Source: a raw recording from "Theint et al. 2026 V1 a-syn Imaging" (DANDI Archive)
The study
Lewy body dementias involve alpha-synuclein aggregates in cortical neurons. Thy1-jRGECO1a mice were injected in primary visual cortex (V1) with either alpha-synuclein pre-formed fibrils, which seed aggregates, or a control solution, then imaged awake through a cranial window over the following months.

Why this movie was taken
It is one of many recordings, made to follow spontaneous and visually evoked activity. Here an awake, head-fixed mouse faces a black screen 3 months after injection; the file does not say which injection it got. Two-photon imaging of upper V1 layers shows jRGECO1a, a red calcium indicator that brightens when neurons fire; it does not report aggregates. Left: fluorescence. Right: rise above each pixel's 30th percentile in this clip, black 0% to white +66%, smoothed, dim pixels damped; faint flickering grain is photon noise. Pixel 1.1 µm. The clip is a 59.6 s excerpt, 150 frames, each averaging 4 raw frames (10 Hz raw, so 0.4 s per frame), so brief events are blurred. Frames were rigidly aligned; motion in depth remains and bleaching is uncorrected. The view may be rotated or mirrored.

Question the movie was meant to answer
Which cells and processes in this field show spontaneous calcium activity, how often, and are any events simultaneous?

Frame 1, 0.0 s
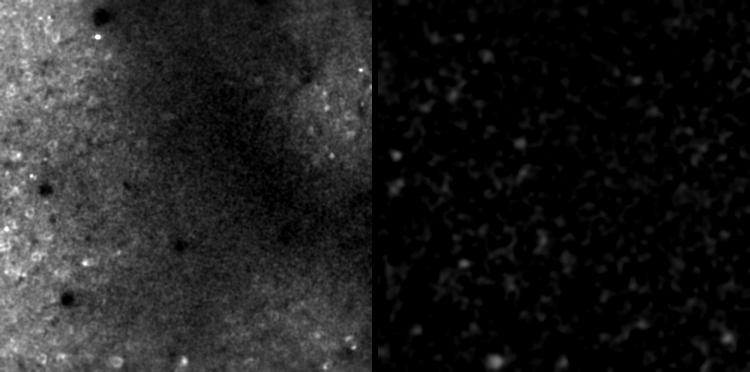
The cortex here is upper-layer V1 of an awake mouse, where Thy1-driven jRGECO1a fills mainly excitatory neurons and the dense neuropil of dendrites and axons between them. When such a neuron fires, voltage-gated channels admit calcium, the indicator binds it and brightens within tens of milliseconds, then fades as calcium is cleared. In V1 of anaesthetised Thy1-jRGECO1a lines the signal halves in only about 110 to 180 ms (PMC6181368), against about 390 ms when a virus delivers more indicator (PMC4846379), so a single burst should last one or two of these 0.4 s frames. Several somata along one side and the lower margin appear as rings, because the indicator is largely kept out of the nucleus. Small, steady-looking bright puncta may be cut processes or indicator trapped in lysosomes, which is known for jRGECO1a and responds little to calcium (PMC4846379), so brightness alone does not mean activity. The round dark holes are probably blood vessels in cross-section, and the broad dim band is probably the shadow of a surface vessel, where activity will be hard to detect.

With a black screen, any firing should come from ongoing cortical and thalamic drive and from the animal's behavioural state. Aggregates are not reported and the injection is unknown, so a disease effect cannot be judged.

At this moment the network is quiet: most of the field stays near baseline with only noise-level grain. One ring-shaped soma at the lower margin sits modestly above its baseline, possibly weak firing or the tail of an earlier transient.

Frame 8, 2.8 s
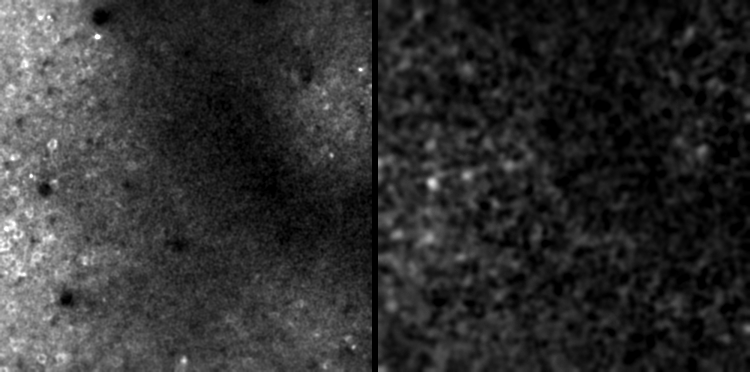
Scattered neurons give brief signals, followed by the first modest lift of the whole neuropil. A spot beside the lower vessel is up at 0.4 s and again at 1.2 to 1.6 s, probably two short bursts. Two separate soma-sized spots in the well-labelled tissue toward the upper margin brighten at different times, one over 1.2 to 1.6 s and the other at 2.0 s. Signals of one or two frames are what this fast-decaying indicator should give, so weak firing is a fair reading.

At 2.8 s the neuropil rises by about 8% over the field, after a 5% lift at 2.0 s that was gone by 2.4 s. In other V1 recordings neuropil calcium fluctuates together over at least 200 µm (PMC5519560), because it pools many dendrites and axons sharing input. That could be happening here, since compact static puncta, which should dim or brighten with focus, hardly change. Several spots on the well-labelled side join it, but too few for a population burst. The strongest sits at a vessel's edge, where a small displacement could mimic calcium entry, so that one needs caution.

The lower-margin soma I read as possibly firing has faded, as the tail of an earlier transient would.

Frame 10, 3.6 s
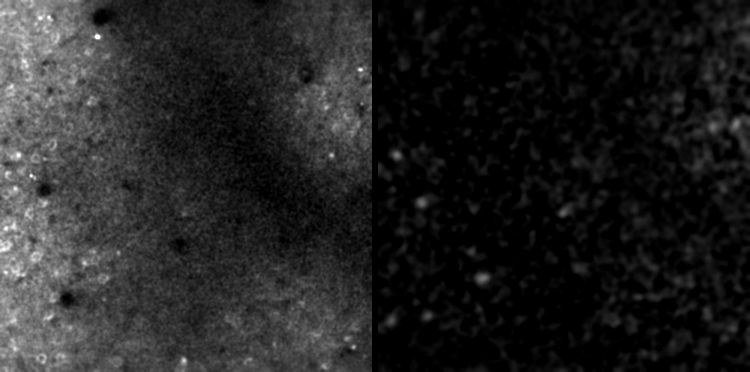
The shared neuropil rise fades without becoming a sustained event. It halves by 3.2 s and is back at baseline by 3.6 s. This does not argue against calcium, because Thy1-jRGECO1a in V1 halves within about 0.2 s once firing stops (PMC6181368), so a brief volley of shared input would end about this quickly. The spot at the vessel's edge falls to a quarter in the same step, as a single burst would.

Other neurons now take over. A soma near the upper margin peaks at 3.2 s. A soma near the lower vessel is equally bright at 3.2 and 3.6 s, longer than one burst should last, so it probably keeps firing. Its ring looks clearer too, but calcium brightens exactly the ring of cytoplasm that holds the indicator, so a sharper ring is not in itself evidence of focus. Two weaker spots, one near the densely labelled margin and one on the other side of the same vessel, are still strengthening at 3.6 s. Their overlap could mean shared input, though three weak signals can coincide by chance.

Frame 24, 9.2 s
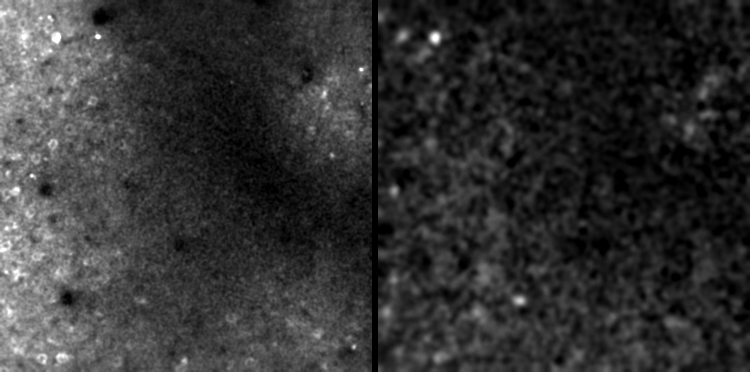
Individual neurons now give convincing spontaneous calcium transients, and one small group fires together. A soma in the well-labelled tissue is strongly bright at 5.6 s, almost back to baseline at 6.0 s, bright again at 6.4 s and down at 6.8 s. That return between peaks means two short bursts 0.8 s apart, each rising and clearing within a frame or so. A second soma, near the upper margin, climbs at 8.0 s and stays very bright from 8.4 to 9.2 s. With so fast an indicator, that plateau means sustained firing. A third, also in the well-labelled tissue, is up at 7.6 and 8.0 s only. All three stand out from their surroundings and fire at separate times.

At 6.8 s, with the neuropil quiet, four distant sites rise in one frame: a pair of compact profiles near a lower corner about 23 µm apart, a soma in the well-labelled tissue and a cell at the densely labelled margin. They span over 400 µm, while a static punctum beside the pair does not change, so focus is an unlikely cause. Shared input or mutual connections could recruit them, but one coincidence is not proof.

The neuropil lifts at 6.0 s and again at 8.8 to 9.2 s, separately from these events, probably through wider shared input.

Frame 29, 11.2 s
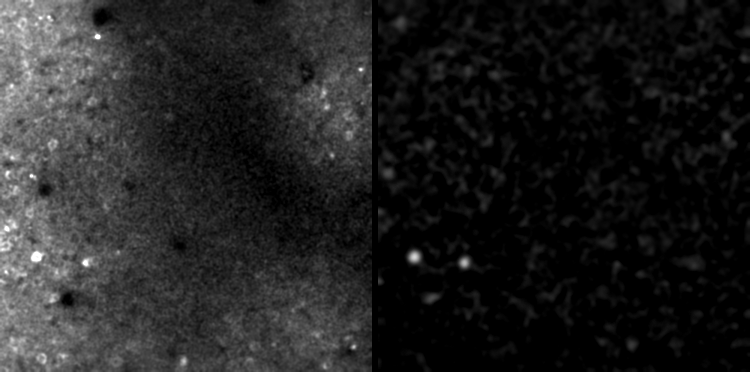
A third strongly firing neuron, above the lower vessel, takes over. Its ringed soma is modestly up at 10.4 s, the strongest signal in the field at 10.8 s, and dimmer but still bright at 11.2 s. A rise spread over two frames and a slow fall suggest several bursts, or firing that tapers, and neighbouring tissue does not rise with it.

A smaller spot nearby fires on its own schedule. It is up at 10.0 and 10.4 s, at baseline at 10.8 s when the large soma peaks, and bright again at 11.2 s. Clearing and returning this fast is what repeated short bursts look like with a fast indicator, and the mismatch in timing argues against coupling. Across the shadow another soma gives one strong single-frame signal at 10.4 s, again a brief burst.

The upper-margin soma drops from its long plateau to a weak signal by 9.6 s, as expected when sustained firing stops. Scattered spots rise at 9.6 s on both sides of the shadow, with the neuropil still up, and most fade by 10.0 s. Their number is no more than independent firing would give by chance, so they do not establish a synchronous event.

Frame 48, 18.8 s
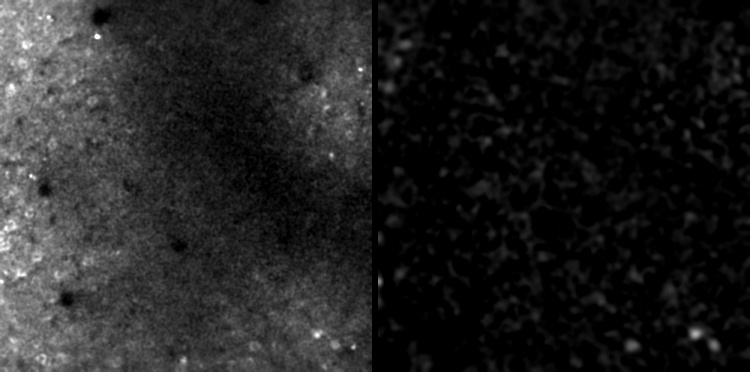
Single neurons keep firing in turn, but one small group now fires together repeatedly. The four sites that rose at 6.8 s rise in the same frames at 17.2 and 18.8 s: the lower-corner pair, the soma in the well-labelled tissue and the cell at the densely labelled margin. The neuropil is quiet each time, the static punctum beside the pair keeps its brightness, and three of the four clear within a frame while the margin cell stays up for longer. A thin process links the two profiles of the pair, so these may belong to one neuron or to two contacting cells. The other members lie more than 250 µm away. Repeated co-firing across that distance suggests a small ensemble sharing input, as described in the spontaneous activity of awake V1 (PMC8376248).

Elsewhere, a soma in the dimmer tissue toward the lower margin fires at 12.4 s and again at 14.8 s, quiet in between. At 13.6 s a strong soma near the upper vessel and some neighbours rise with a modest neuropil lift. That soma is still bright at 14.0 s, and the number of cells joining is within chance. A soma across the shadow is bright at 18.0 and 18.4 s. The small neighbour of the third neuron recurs weakly without it.

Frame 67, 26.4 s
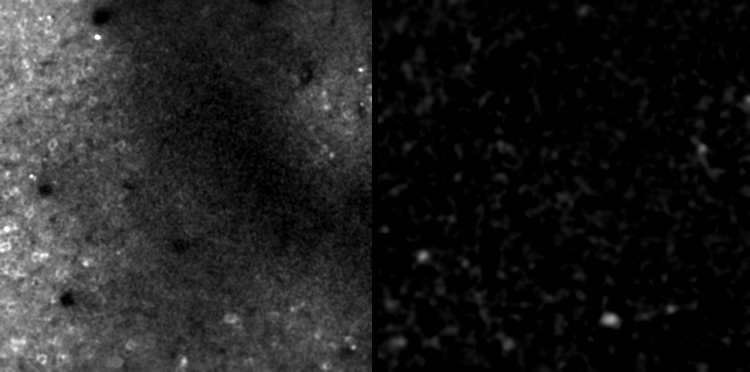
The small ensemble fires once more while other neurons continue in turn. At 22.0 s the lower-corner pair, the soma in the well-labelled tissue and the margin cell rise together for the fourth time, again in quiet neuropil. The pair and the soma are nearly gone by 22.4 s, while the margin cell stays bright. The static puncta vary more than usual in this one frame, but the same set returning supports real co-firing.

Between such events single somata dominate. One near the lower margin fires at 20.0 s and one beside the left-side vessel at 21.2 s, each clearing almost fully within a frame. One in the bright tissue across the shadow is strong at 23.6 and 24.0 s and down by 24.4 s, its second episode after 18.0 s. A soma in the dimmer lower tissue behaves differently: it is weakly up from about 23.2 s and climbs to its brightest at 26.4 s while the neuropil falls quiet, so it is probably firing repeatedly.

The neuropil lifts at 20.0 to 20.4 s and at 24.0 s and is quiet near 22.4 s. Shared input, perhaps with arousal, could drive these lifts, and few somata join them.

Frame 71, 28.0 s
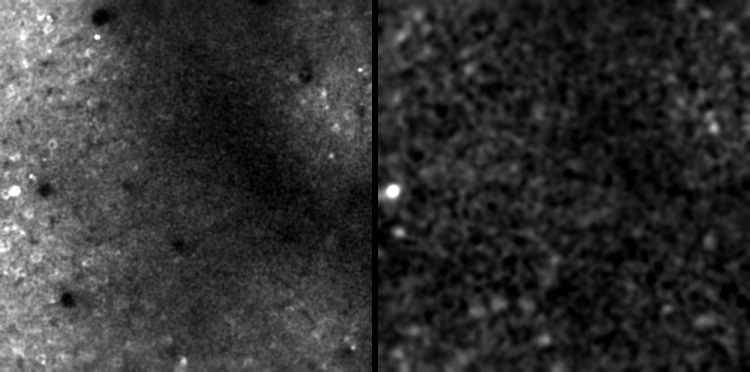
Activity picks up: several neurons fire in quick succession while the neuropil climbs. The soma in the dimmer lower tissue is still bright at 26.8 s and near baseline at 27.2 s, as expected for a fast indicator once repeated firing ends.

A soma beside the lower vessel is strong at 27.2 s, about half as bright at 27.6 s and weak by 28.0 s, a clear burst and clearance. Across the shadow, one soma rises at 27.2 s and peaks at 27.6 s, and a weaker spot joins it at 27.6 s. Both fall within a frame, which is normal here, so brief firing is likely.

At 28.0 s a margin soma becomes the strongest signal, probably a burst admitting much calcium, since its neighbours rise far less. It was quiet at 27.6 s, so these peaks are staggered rather than simultaneous.

The neuropil stays about 6 to 9% above baseline from 27.2 to 28.0 s. Rings that sharpen at the densely labelled margin fit rising cytoplasmic calcium. Static puncta keep their usual brightness at 27.2 s, so a change of focus is not needed to explain the lift. Sustained shared input or arousal is the more likely cause.

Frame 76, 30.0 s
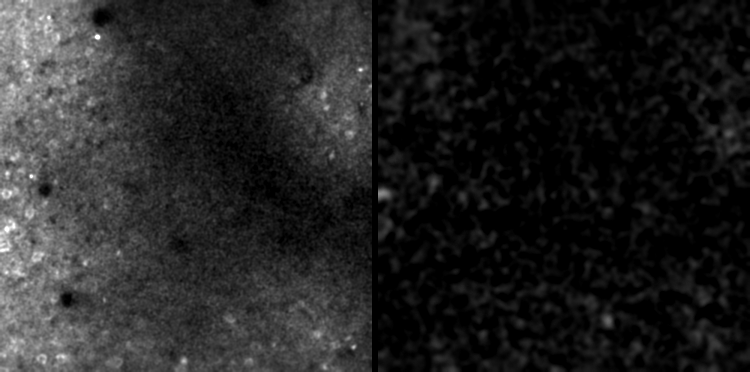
Several neurons fire together, and this time the number is greater than chance would give. At 28.8 s about a dozen separate sites rise in one frame, including somata in the mid-field, near the lower vessel and along the lower margin. If each site kept its own events but at random times, a single frame would almost never collect this many. Their shared time course is that of calcium: near baseline at 28.4 s, high at 28.8 s, roughly half to two-thirds as bright at 29.2 s and gone by 29.6 s. Shared input driving brief spiking is the simplest reading. The rings that appear with them are the cytoplasm filling with calcium, although a small contribution from focus cannot be excluded.

Two cells at the densely labelled margin overlap with the group but follow their own course. The margin soma stays very bright at 28.4 s, is dimmer at 28.8 s and gone after 29.2 s, so its firing simply tapers. Another at the field's edge is bright from 28.4 to 29.2 s, which implies continued firing.

The neuropil was already raised from 27.2 s, peaks again at 29.2 s and then falls. By 30.0 s the field is almost silent, so the burst was brief.

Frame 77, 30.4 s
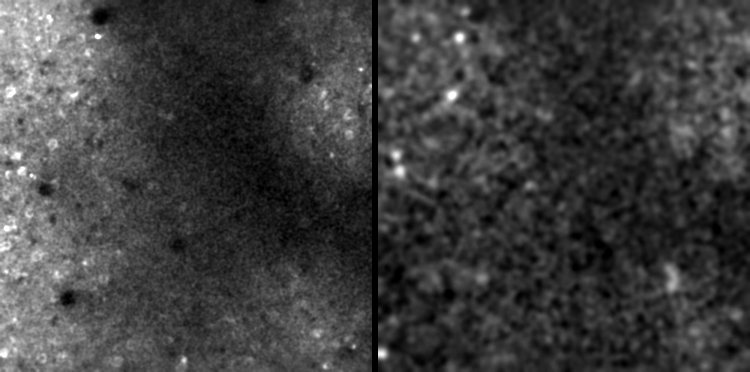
The quiet at 30.0 s gives way within one frame to the largest neuropil rise so far, about 15% over the whole field. Several compact spots brighten with it: near and below the upper vessel, as a pair by the densely labelled margin, and at a lower corner. A curved patch in the dimmer lower tissue and a faint thin process near the bright pair, probably a dendrite, also show.

Two things seem to happen at once. The fine texture between active cells changes in a step here, so the imaged plane has slipped a little, probably because the mouse moved. Yet the puncta that keep a steady brightness change by only about 2%, where the neuropil around them rises by 12%, and the vessels stay dark. Neither a change in overall brightness nor focus alone explains that well. A real volley of calcium in dendrites and axons, as shared input or arousal accompanying a movement would cause, is therefore likely.

The number of cells rising, about ten, is still within chance for this field, so a somatic population burst is not shown. The slip may have brought some of these cells into view, so their firing is less certain than the neuropil rise.

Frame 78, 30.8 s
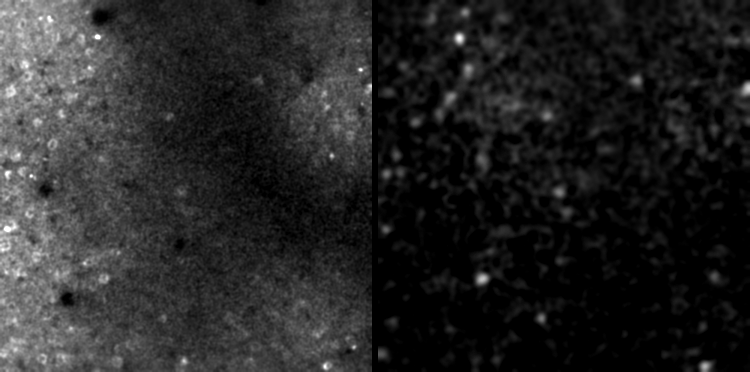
The field-wide neuropil rise is over within 0.4 s, although the imaged plane stays where it slipped to at 30.4 s. A change of plane that persists cannot account for a lift that collapses. Brief shared activity can, since Thy1-jRGECO1a halves within about 0.2 s in V1 (PMC6181368). The pair at the densely labelled margin nearly vanishes with the neuropil, and the curved patch and thin process fade too.

Different somata now stand out: some in the mid-field, one beside the lower vessel, others across the shadow and near the lower margin. The one beside the lower vessel and one mid-field cell also fired in the 28.8 s event, but two other members of that group stay silent, so this is not the same event returning. With the neuropil at baseline, these cells are probably firing on more selective input. Some may simply be better focused in the new plane.

The soma beside the upper vessel stays bright while its surroundings darken, so it is probably still firing. The spot below that vessel has roughly halved, as clearance after a burst would produce.

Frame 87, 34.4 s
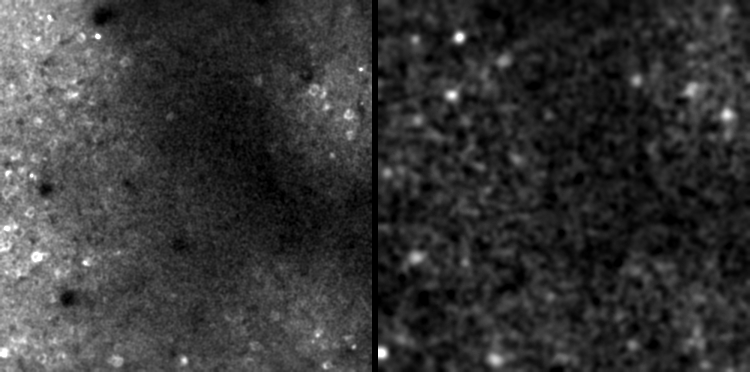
The network falls almost silent and then fires together. By 32.0 s the neuropil is about 9% below its baseline across the whole field while the static puncta keep their brightness. A dimmer image would dim them as well, so this is probably a real pause in ongoing activity. Only a few cells stay up, including the one at the densely labelled margin that belonged to the earlier four-site group.

The soma beside the lower vessel fades through 31.2 s and is gone by 32.0 s. One at the shadow's edge is strong at 32.8 s, weaker at 33.2 s and down at 33.6 s, as short bursts would give. The soma beside the upper vessel drops out and returns at 32.4 s, consistent with repeated firing.

At 34.4 s the neuropil rises about 11% and some fourteen sites rise in the same frame, across the shadow, along both labelled margins and below the upper vessel. That is more than independent firing would give by chance, from near baseline one frame earlier. The rings that appear are cytoplasm filling with calcium, and the puncta show no abnormal change. Shared input or arousal reaching cells across the field is the likeliest cause, though without a record of behaviour the trigger is unknown.

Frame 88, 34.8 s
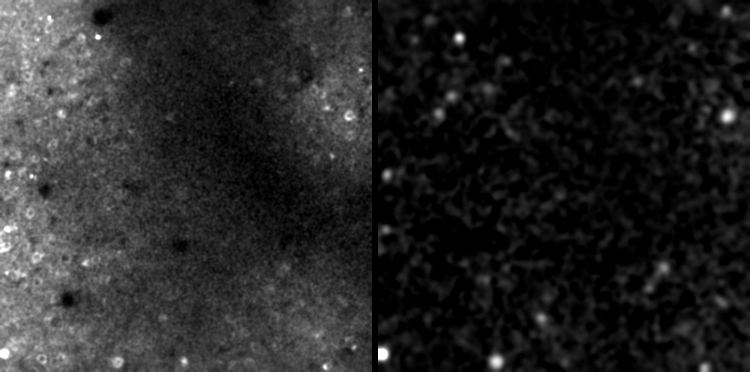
The broad neuropil lift is gone within 0.4 s, a fall quick enough for brief shared activity to end, given how fast this indicator decays in Thy1 mice. The cells that rose with it now separate. The one in the densely labelled tissue above the lower vessel and the paired ring across the shadow lose most of their signal within the frame, as after a single short burst, and a soma below the upper vessel roughly halves.

Four compact signals instead hold or strengthen as their surroundings darken: just below the upper vessel, across the shadow, at a lower corner and on the lower margin. With an indicator this fast, holding a signal means continued spiking. The ringed soma across the shadow is a good example, since it brightens slightly while its neighbour fades, and its crisper ring fits more calcium in the cytoplasm.

These four cells lie hundreds of micrometres apart and rose together in the previous frame. They probably received the same input and then fired for longer than the rest. Several weaker spots appear only now and remain unconfirmed.

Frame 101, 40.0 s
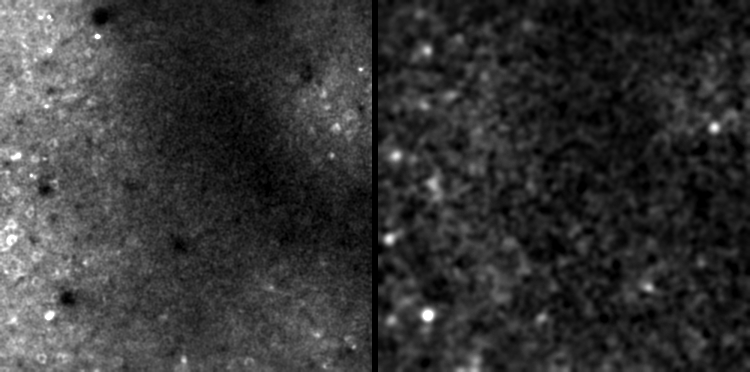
Neurons keep firing sparsely, several of them repeatedly. The soma just below the upper vessel dips at 35.2 s, recovers through 36.0 s and only then fades, staying weakly up through 38.4 s. That uneven course is repeated firing of one cell, as clearance alone would be over within a frame or two. The ringed soma across the shadow falls to baseline by 35.2 s and gives a second brief burst at 37.6 s.

At 37.2 s about ten sites rise in one frame, the strongest being two somata in the dimmer lower tissue, with others in the well-labelled and mid-field tissue. The neuropil is only slightly raised. This is near, but not above, what chance would give. One of those lower somata fires again at 38.8 s, when another lower soma, active at 35.2 to 36.0 s and from 38.4 s, is also bright. They overlap there, so they are not strictly alternating. A mid-field soma spans 37.6 to 38.4 s.

Scattered somata appear at 39.2 s and most are replaced by others at 40.0 s. At 40.0 s a soma below the lower vessel is strongest, newly firing, as the neuropil lifts by about 11%, probably through shared input.

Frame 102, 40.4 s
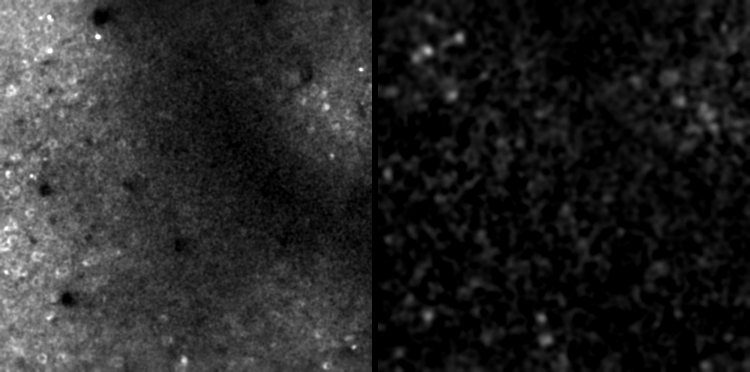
The neuropil lift at 40.0 s is over within 0.4 s, as brief shared activity would be with so fast an indicator. Static puncta change little across it, so movement in depth is not required. Rings at the densely labelled margin stand out against the darker neuropil.

The soma below the lower vessel, strongest at 40.0 s, keeps a little under half of its signal in the same place. That is an ordinary fall here after a short spike burst, and with its quiet state just before, it makes a convincing transient. Two bright spots along the densely labelled margin and the soma across the shadow fade with it. Their overlap at 40.0 s could reflect shared input, but so few cells can coincide by chance.

Near the upper margin one soma remains as bright as before despite the quieter neuropil, so it is probably still firing, and weaker neighbours join it. A lower-field spot also persists, with a new neighbour, and weak firing is the simplest reading.

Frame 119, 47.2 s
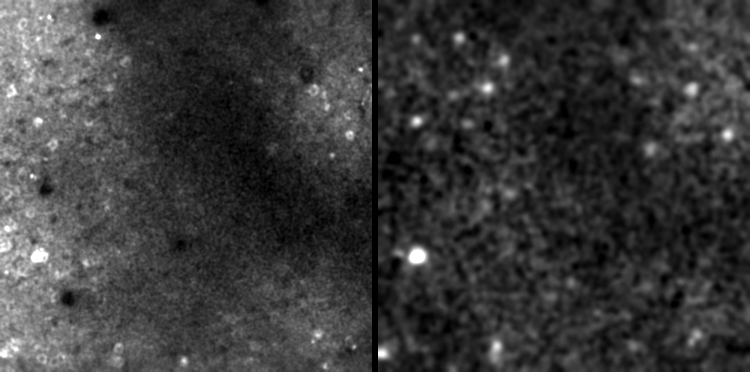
After a run of separate events, the network fires together again. One soma on the lower margin fires at 41.6 s. At 42.4 s a soma in the dimmer lower tissue more than doubles its brightness, one of the largest calcium rises in the clip so far, and is still strong at 42.8 s. At 44.8 s two somata, one on the lower margin and one in the well-labelled tissue, fire strongly in the same frame. Two others, in the well-labelled tissue and near the upper margin, flicker between weak and strong from 41.6 to 44.0 s, which suggests repeated firing. The first of them fires alone at 46.8 s.

Around 46.0 to 46.4 s the neuropil sinks below baseline while static puncta keep their brightness, so ongoing activity has probably paused.

At 47.2 s the neuropil rises about 13% and some thirteen sites rise at once, more than chance would give. Eight of the fourteen sites active now were also active in the 34.4 s event, where about one would be expected. A recurring group therefore seems to answer a shared drive. The strongest is a neuron in the densely labelled tissue above the lower vessel, whose whole soma goes past the top of the scale, probably a burst admitting much calcium.

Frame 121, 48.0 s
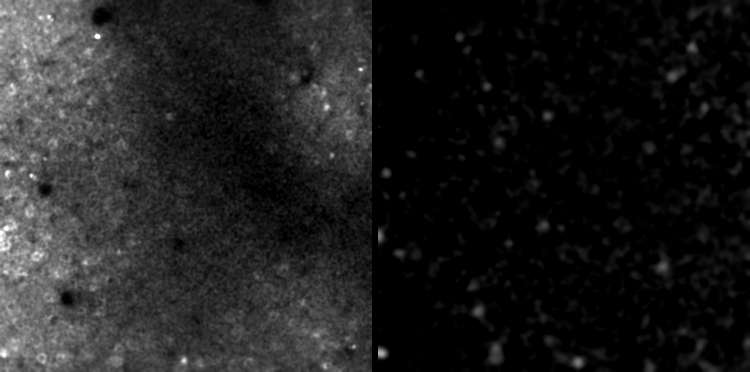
The neuron that fired so strongly at 47.2 s loses its calcium signal in place: past the top of the scale, then modest at 47.6 s and barely above baseline at 48.0 s. Its position stays fixed. The change from a filled soma to a ring is what clearance should look like, because the cytoplasm holds most of the indicator. A fall of this size within a frame is ordinary for Thy1-jRGECO1a, so it is one of the clearest bursts here.

The other members of the event follow different courses. A lower-margin soma strengthens at 47.6 s before fading, a soma in the upper labelled tissue holds until 47.6 s, and one at a lower corner is still up at 48.0 s, as longer firing would produce. A ringed soma across the shadow fades at once. They began in the same frame, more of them than chance explains, so a common input is likely, with each cell then firing for its own duration. Static puncta vary more than usual at 47.6 s, so a small shift may colour that frame.

By 48.0 s the neuropil is just below baseline, as though the network pauses briefly after the event.

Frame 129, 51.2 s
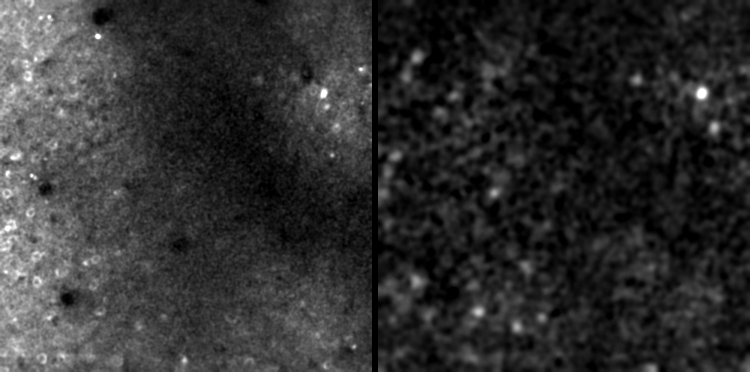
Neurons across the shadow give the most notable activity here, in a local group rather than field-wide. One soma at the shadow's edge is bright at 49.6 s, much weaker in place at 50.0 s, bright again at 50.8 s and dimmer at 51.2 s, so it probably fired two short bursts. At 50.8 s several neighbours nearer the vessel brighten with it. The neuropil there rises by up to about 15%, against only a few percent on the densely labelled side. Shared local input is the likeliest cause, since static puncta in that patch do not change consistently. By 51.2 s most neighbours have faded within a frame, as short bursts do, but one soma within that patch becomes the strongest signal, probably newly firing.

The dip at 48.0 s is brief, with the neuropil up again by 48.4 s. A margin soma is strong at 48.4 and 48.8 s, nearly gone at 49.2 s and back at 50.8 s, which two separate bouts of firing would produce. At 51.2 s spots near the lower vessel appear and rings stand out across the densely labelled side. Some of these cells were already rising at 50.8 s, but too few start together for a field-wide event.

